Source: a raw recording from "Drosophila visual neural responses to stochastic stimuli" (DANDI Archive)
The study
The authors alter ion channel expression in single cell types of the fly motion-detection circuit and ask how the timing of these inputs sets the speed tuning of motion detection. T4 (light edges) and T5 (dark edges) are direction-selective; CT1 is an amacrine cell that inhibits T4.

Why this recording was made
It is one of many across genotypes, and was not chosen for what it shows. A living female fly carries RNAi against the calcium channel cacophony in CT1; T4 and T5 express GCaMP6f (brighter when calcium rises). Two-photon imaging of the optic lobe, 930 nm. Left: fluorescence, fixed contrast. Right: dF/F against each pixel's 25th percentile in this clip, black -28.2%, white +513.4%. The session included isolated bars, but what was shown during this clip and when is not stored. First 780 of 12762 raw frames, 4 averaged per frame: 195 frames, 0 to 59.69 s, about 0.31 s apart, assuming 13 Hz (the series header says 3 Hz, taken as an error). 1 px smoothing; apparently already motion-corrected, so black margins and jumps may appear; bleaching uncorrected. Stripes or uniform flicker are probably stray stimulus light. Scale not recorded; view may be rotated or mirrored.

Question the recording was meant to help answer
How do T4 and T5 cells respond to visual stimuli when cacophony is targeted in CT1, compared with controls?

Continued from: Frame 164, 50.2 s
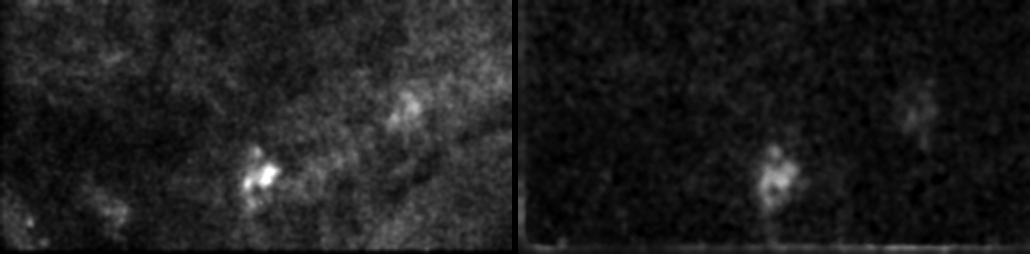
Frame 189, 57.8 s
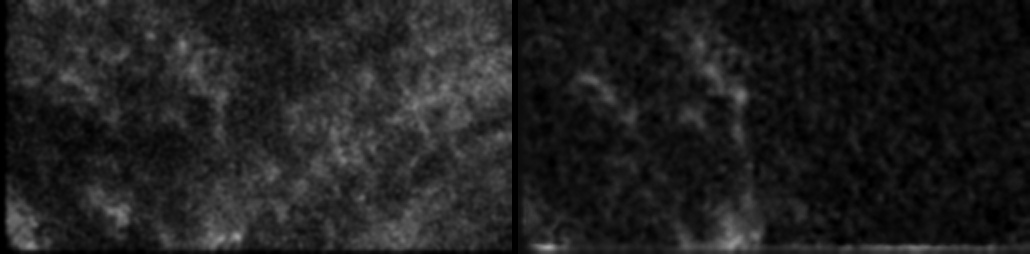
The T4/T5 cells clear their calcium, stay quiet for several seconds, and then show a modest new response in the upper and lower regions that carried the earlier waves. The beaded cluster strong at 50.2 s persists to 51.1 s and is almost at baseline by 51.4 s. A faint patch across the dark tissue at 52.6 s is gone by 52.9 s, too weak to separate from noise or drift. GCaMP6f then stays near baseline through 56.9 s, a third long silence with CT1 targeted.

From 57.2 s the lower-margin patch and the arched process farthest from the band begin to rise, and by 57.8 s they are joined by a branched group nearer the band. All are well below earlier peaks, while the broad band stays quiet. A thin process joins the inner upper group to the marginal patch, supporting a neurite link like the strands at 12.3 s. The gradual build over three frames in processes that were active before favours real calcium and a shared visual drive, but the correction margin and tissue corner shift too, so refocusing could reveal some of these neurites. No effect of CT1 knockdown can be read from this.

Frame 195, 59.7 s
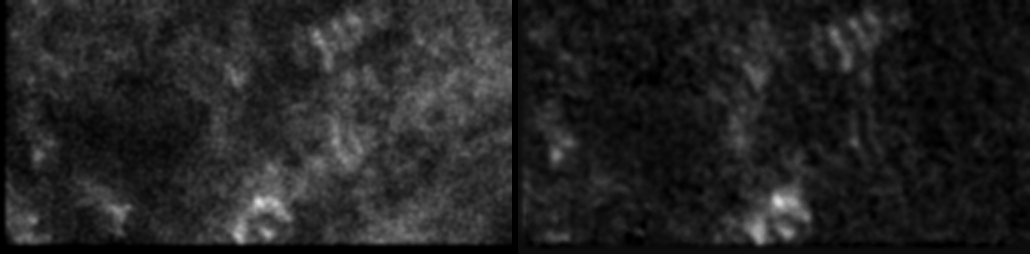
T4 and T5 activity passes from the groups that rose at 57.8 s to neighbours on the outer-band side, probably following a moving stimulus. In the upper region, GCaMP6f peaks in the arched process farthest from the band at 58.2 s and in the inner branched group at 58.5 s; both have largely faded by 59.4 s. Meanwhile a beaded group farther toward the outer band rises from about 58.2 s. The lower-margin patch extends the same way: a bead beside it brightens from 58.5 to 59.1 s and becomes part of an open arch by 59.7 s. This shift runs opposite to the inward wave of 33 to 35 s and in the same direction as the wave of 11.7 to 12.9 s. Stimuli moving in opposite directions could explain that, though sequential flashes could mimic it.

The beaded group holds steady from 58.8 to 59.4 s and is clearly stronger at 59.7 s, as parallel stripes matching the loop-like processes of the inward wave. The cleft blurs at 59.4 s, so movement probably distorts some shape and timing. Responses can still travel with CT1 targeted, but their direction selectivity and speed tuning remain untested without stimulus records and controls.

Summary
T4 and T5 cells compare differently timed inputs from neighbouring points in visual space, and CT1 supplies inhibition to both (PMC6338461). Here GCaMP6f shows T4/T5 calcium as bursts in small groups of processes, separated by near-silence. A brief diffuse brightening at 0.3 s and a small transient (about 1.2 s) came first. Activity then built from 8.6 s, and waves passed toward the outer band at 11.7 to 12.9 s. Staggered outer-band responses followed at 13.5 to 15.4 s, a local one at 19.7 to 22 s, and an inner-end one at 24.9 to 26.8 s. The clearest sequence ran from 32.3 to 35.7 s, when activity moved inward from the outer band through successive groups, with a parallel shift in a second region. Further bursts came at 46.2 to 48.0 s and 48.3 to 51.1 s, and a weaker one from 57.2 s again travelled toward the outer band. Most strong signals fell to half within about 0.3 to 0.6 s of their peak. Visual stimuli probably drove the main bursts, but fly movement and refocusing altered some shapes and decays, especially around 25 to 27 s.

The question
The movie answers this only in part. With cacophony RNAi in CT1, T4/T5 cells still respond strongly, often several-fold above baseline (14.2, 32.6, 34.2 and 46.8 s). Activity still passes between neighbouring groups, in both directions, and returns to quiet (36.9 to 43.4 s). Clips from three control flies (cac RNAi or slo transgene without target, Mi1 driver alone) show their main activity at nearly the same times: about 9 to 15, 24 to 26, 33 to 36, 45 to 48 and from 58 s. Their active area follows this movie's closely (correlation 0.5 to 0.7, within one frame). The main bursts are therefore probably driven by a stimulus sequence common to these sessions, and the silences probably reflect gaps in it. Strong, brief, travelling responses are not special to the knockdown, and they are no larger here than in controls. Half-decay was about 0.46 s here and in a second knockdown fly, against 0.39 to 0.42 s in the three controls. That difference is below the 0.31 s sampling interval, with planes and regions unmatched, so it is at most a hint. A third knockdown fly showed much slower, drifting changes that could not be compared. With no stimulus record or measure of knockdown, and T4 and T5 sharing one indicator, direction selectivity and speed tuning remain unjudged.

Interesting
1. The same processes respond in sweeps of opposite direction. The loop-like group has nearly the same pattern at 34.2 s (inward wave) and at 59.7 s (outward), and the patch peaking at 12.6 s (outward) matches the swelling at 34.2 s (inward). Every column holds all four T4 subtypes with overlapping dendrites (PMC13096777), so intermingled cells preferring different directions could explain this, as could weak selectivity. Confidence is moderate for the overlap, low for the cause. Opposite-direction edges, with T4 and T5 labelled separately, would test it.

2. The loop-like processes kept about 40% of their signal at 35.7 s, 1.5 s after peaking, while the swelling beside them lost over 90% within 0.9 s. Longer drive, weaker local inhibition, slower calcium clearance or a change of focus could cause this. Confidence is moderate for the difference, low for the cause. Repeated brief flashes, imaged with calcium and voltage indicators in knockdown and control flies, would separate these.

3. Two regions shifted activity in parallel (11.7 to 12.9 s, 34.2 to 35.4 s), with thin neurites apparently between them. They may be compartments of the same or related columns. Confidence is moderate for the pairing, low for the identity. Sparse labelling with volumetric imaging would show whether single cells span both.

